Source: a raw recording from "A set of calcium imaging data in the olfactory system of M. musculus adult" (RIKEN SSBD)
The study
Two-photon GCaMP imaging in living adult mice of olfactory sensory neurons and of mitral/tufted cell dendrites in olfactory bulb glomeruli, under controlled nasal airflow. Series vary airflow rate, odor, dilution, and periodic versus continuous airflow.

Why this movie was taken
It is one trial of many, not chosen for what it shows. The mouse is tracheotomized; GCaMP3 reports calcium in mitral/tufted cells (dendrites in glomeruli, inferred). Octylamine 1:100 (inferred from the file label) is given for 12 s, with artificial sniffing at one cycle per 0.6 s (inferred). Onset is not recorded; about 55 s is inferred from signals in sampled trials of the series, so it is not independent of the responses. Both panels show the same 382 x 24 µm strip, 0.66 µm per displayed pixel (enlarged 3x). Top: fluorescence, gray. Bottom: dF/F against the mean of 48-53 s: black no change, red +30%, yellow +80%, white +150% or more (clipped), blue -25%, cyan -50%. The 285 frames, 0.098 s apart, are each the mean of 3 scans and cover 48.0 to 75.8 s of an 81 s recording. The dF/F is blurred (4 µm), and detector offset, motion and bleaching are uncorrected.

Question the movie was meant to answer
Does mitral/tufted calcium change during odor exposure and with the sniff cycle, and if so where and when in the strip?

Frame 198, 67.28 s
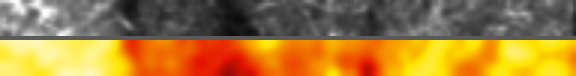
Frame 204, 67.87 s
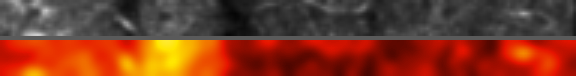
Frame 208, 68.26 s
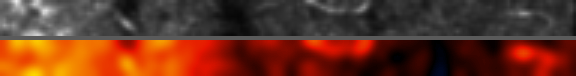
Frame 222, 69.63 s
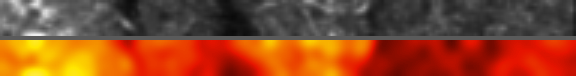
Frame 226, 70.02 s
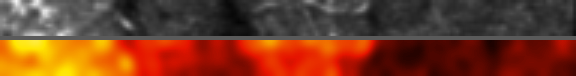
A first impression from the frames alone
A weakly odor-driven zone brightens strongly at odor offset, then repeatedly, without following the sniff. GCaMP3 in this zone stays near +20-50% during the pulse. It exceeds +40% from about 67.09 s, reaches about +70-90% at its core near 67.8 s while its neighbors collapse, and rises again near 68.9, 71.4 and 75.4 s. It has almost no 0.6 s rhythm although the zones on both sides do. The sharp stop at the gap and the opposite sign argue against scattered light. One rebound does not explain repeated episodes. Inference: a separate glomerulus released from lateral inhibition, with external tufted-type bursting or slowly fluctuating inhibition.

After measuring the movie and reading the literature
A quiet glomerulus brightens as odor ends
In one trial in a living mouse, a patch of smell-processing tissue that reacted weakly to an odor brightened at about the time the odor ended, while its neighbors dimmed, and stayed brighter in slow waves that did not follow the imposed sniffing; whether the odor's end caused this could not be tested.

The link to odor end rests on 1 offset in 1 trial, with stimulus timing inferred and no other movie. Tests that would settle it (repeats, varied pulse length, clean air) could not be run.

What is seen is clear. Three of four zones in this strip of mouse olfactory bulb brighten with odor and follow the imposed sniff at about 1.66 Hz. The fourth, a dim zone beside a dark oblique gap, shows no sniff peak after odor: at most 1.6% against 7-11% in the others. Its core stands at 29-40% dF/F just before 67 s, passes 50% at 67.09 s and reaches 75% at 67.87 s while the neighbors fall. It peaks again near 68.9, 71.4 and 75.4 s. Every pixel of the zone takes part.

Processing does not explain this. Light from neighbors leaves up to 31.6 units unaccounted for, against a residual SD of 2.6 before offset. No pixel of the zone clips, and in-plane shifts are at most 0.2 display pixels. Motion in depth is unlikely but has no structural control. Scatter does supply much of the zone's apparent response during the pulse.

The counts narrow the claim. Slow events of at least 3 units number 1 in 7.2 s before odor, 6 in 11.8 s during it and 4 in 8.8 s after. Odor end therefore does not start them or make them more frequent. What changes is their size and the floor on which they ride; the best single level change falls at 67.09 s, near the expected end.

An OFF-type rise in excitability of a separate glomerulus (inferred) is the best reading, at about 50%. Spontaneous activity that grew by coincidence is a serious rival at about 33%, as the largest step, at 71.0 s, has no known trigger. Release from inhibition is untested. The zone never dips below baseline in odor, and it begins to rise while the neighbors are still at their last peak. Late alternation with zone 3 favors competition (r -0.77, uncorrected p 0.013), but spans about three cycles and is absent in baseline, odor and the offset rise.

OFF responses are known: PMC3578271 found them in 2% of responding glomerular regions and tied them to odor end by varying pulse length. PMC4219419 found none in external tufted cells, against the proposed tufted mechanism. What remains new is a detail, larger slow sniff-independent events after odor under fixed sniffing, in one zone. The likely source paper could not be read.

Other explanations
1. Ongoing spontaneous or state-dependent slow activity that grows and happens to step up near 67 s: about 33%. For: 1 event before and 6 during odor, growth from about 58.7 s, larger step at 71.0 s. Against: 1 of the 2 large steps in the 27.8 s coincides with the neighbors' fall.
2. Slow response to the odor that matures near 12 s: about 8%. For: gradual rise in the pulse. Against: abrupt step at 67.1 s. Varied pulse lengths would decide.
3. Change of airflow or valve at odor end: about 6%. The sniff rhythm continues in neighbors; no flow record, so not excluded.
4. Motion in depth: about 2%. In-plane shifts are at most 0.2 display pixels, with an imposed 3-px shift recovered; fine structure is kept (r 0.94-0.97). Pixel values fit baseline less tightly (r 0.82-0.88), in line with uneven calcium. No structural marker.
5. Scattered light or display: under 1% for the offset events. A mix of zones 1, 3, 4 and gap fitted before 67 s leaves up to 31.6 units after it, with residual SD 2.6 before. No zone pixel clips in dF/F (maximum 111%) or gray. Scatter does explain much of the brightening during odor.
Processing: blur (4 um), averaging of 3 scans and a narrow strip can mix borders and hide fast detail, but do not create a 2-3 s rise in one zone with the opposite sign next to it. Aliased heartbeat was not tested; averaging would weaken it. The excerpt omits 0-48 s and 75.8-81 s, so the spontaneous rate rests on only about 7 s and the return to baseline is unseen.

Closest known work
Nearest, PMC3578271 (opened, matching passages): mouse bulb in vivo. Same: calcium rises at odor end, shown by varying pulse length; OFF in 3% of responding juxtaglomerular cells and 2% of 91 responding glomerular regions; 4 of 7 odor-inhibited neurons rebounded. Differs: transient responses; the passages read do not describe enlarged slow events in mitral/tufted dendrites under fixed artificial sniffing. That detail is all that is left as new here, from one trial.
PMC4219419 (opened, passages): occasional off-responses in mitral cells, none in almost 1000 external-tufted cell-odor pairs, against the first reader's tufted idea. Cell bodies.
PMC3610170 (opened, passages): mitral/tufted glomerular imaging; apparent offset responses in awake mice come from sniff bursts. Here sniffing is imposed (per the record).
PMC13116878 (opened, passages): ongoing calcium fluctuations and basal activity in single glomeruli, favoring rival 1; but anesthesia suppressed it in most glomeruli. No odor offset in the passages read.
PMC11908152 (opened, passages): some mitral/tufted glomeruli are suppressed as others are excited; no offset bursting in the passages read.
PMC6597857 (opened, passages): artificial inhalation, suppression, drifting baselines.
PMC5719977 (opened): no match for the offset terms. PMC6397952 (abstract only): mitral/tufted cells responding to concentration decreases.

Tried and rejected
- Locking to every second sniff: the odor-period train peaks at 0.80 Hz (global p 0.007 against AR(1) noise), half the sniff rate being 0.83 Hz. Pooled peak phases p 0.012, but onset phases p 0.16 overall, 0.40 in odor and 0.41 after. Not claimed.
- Gap-subtracted anticorrelation with zone 3 of -0.94 depends on the subtraction; the raw -0.77 is used.
- Circular-shift p values of 0 not trusted with few cycles.
- Repeated events as a consequence of odor end: event counts do not support it.
- Offset as the only large step: rejected, 71.0 s is larger.
- Earlier estimate of the pre-odor event as 5 SD was not measured; it is about 4 SD.
- In-plane motion, scatter, clipping and duplicated frames rejected for the offset events. Registration failed in a check and was rerun in a check.

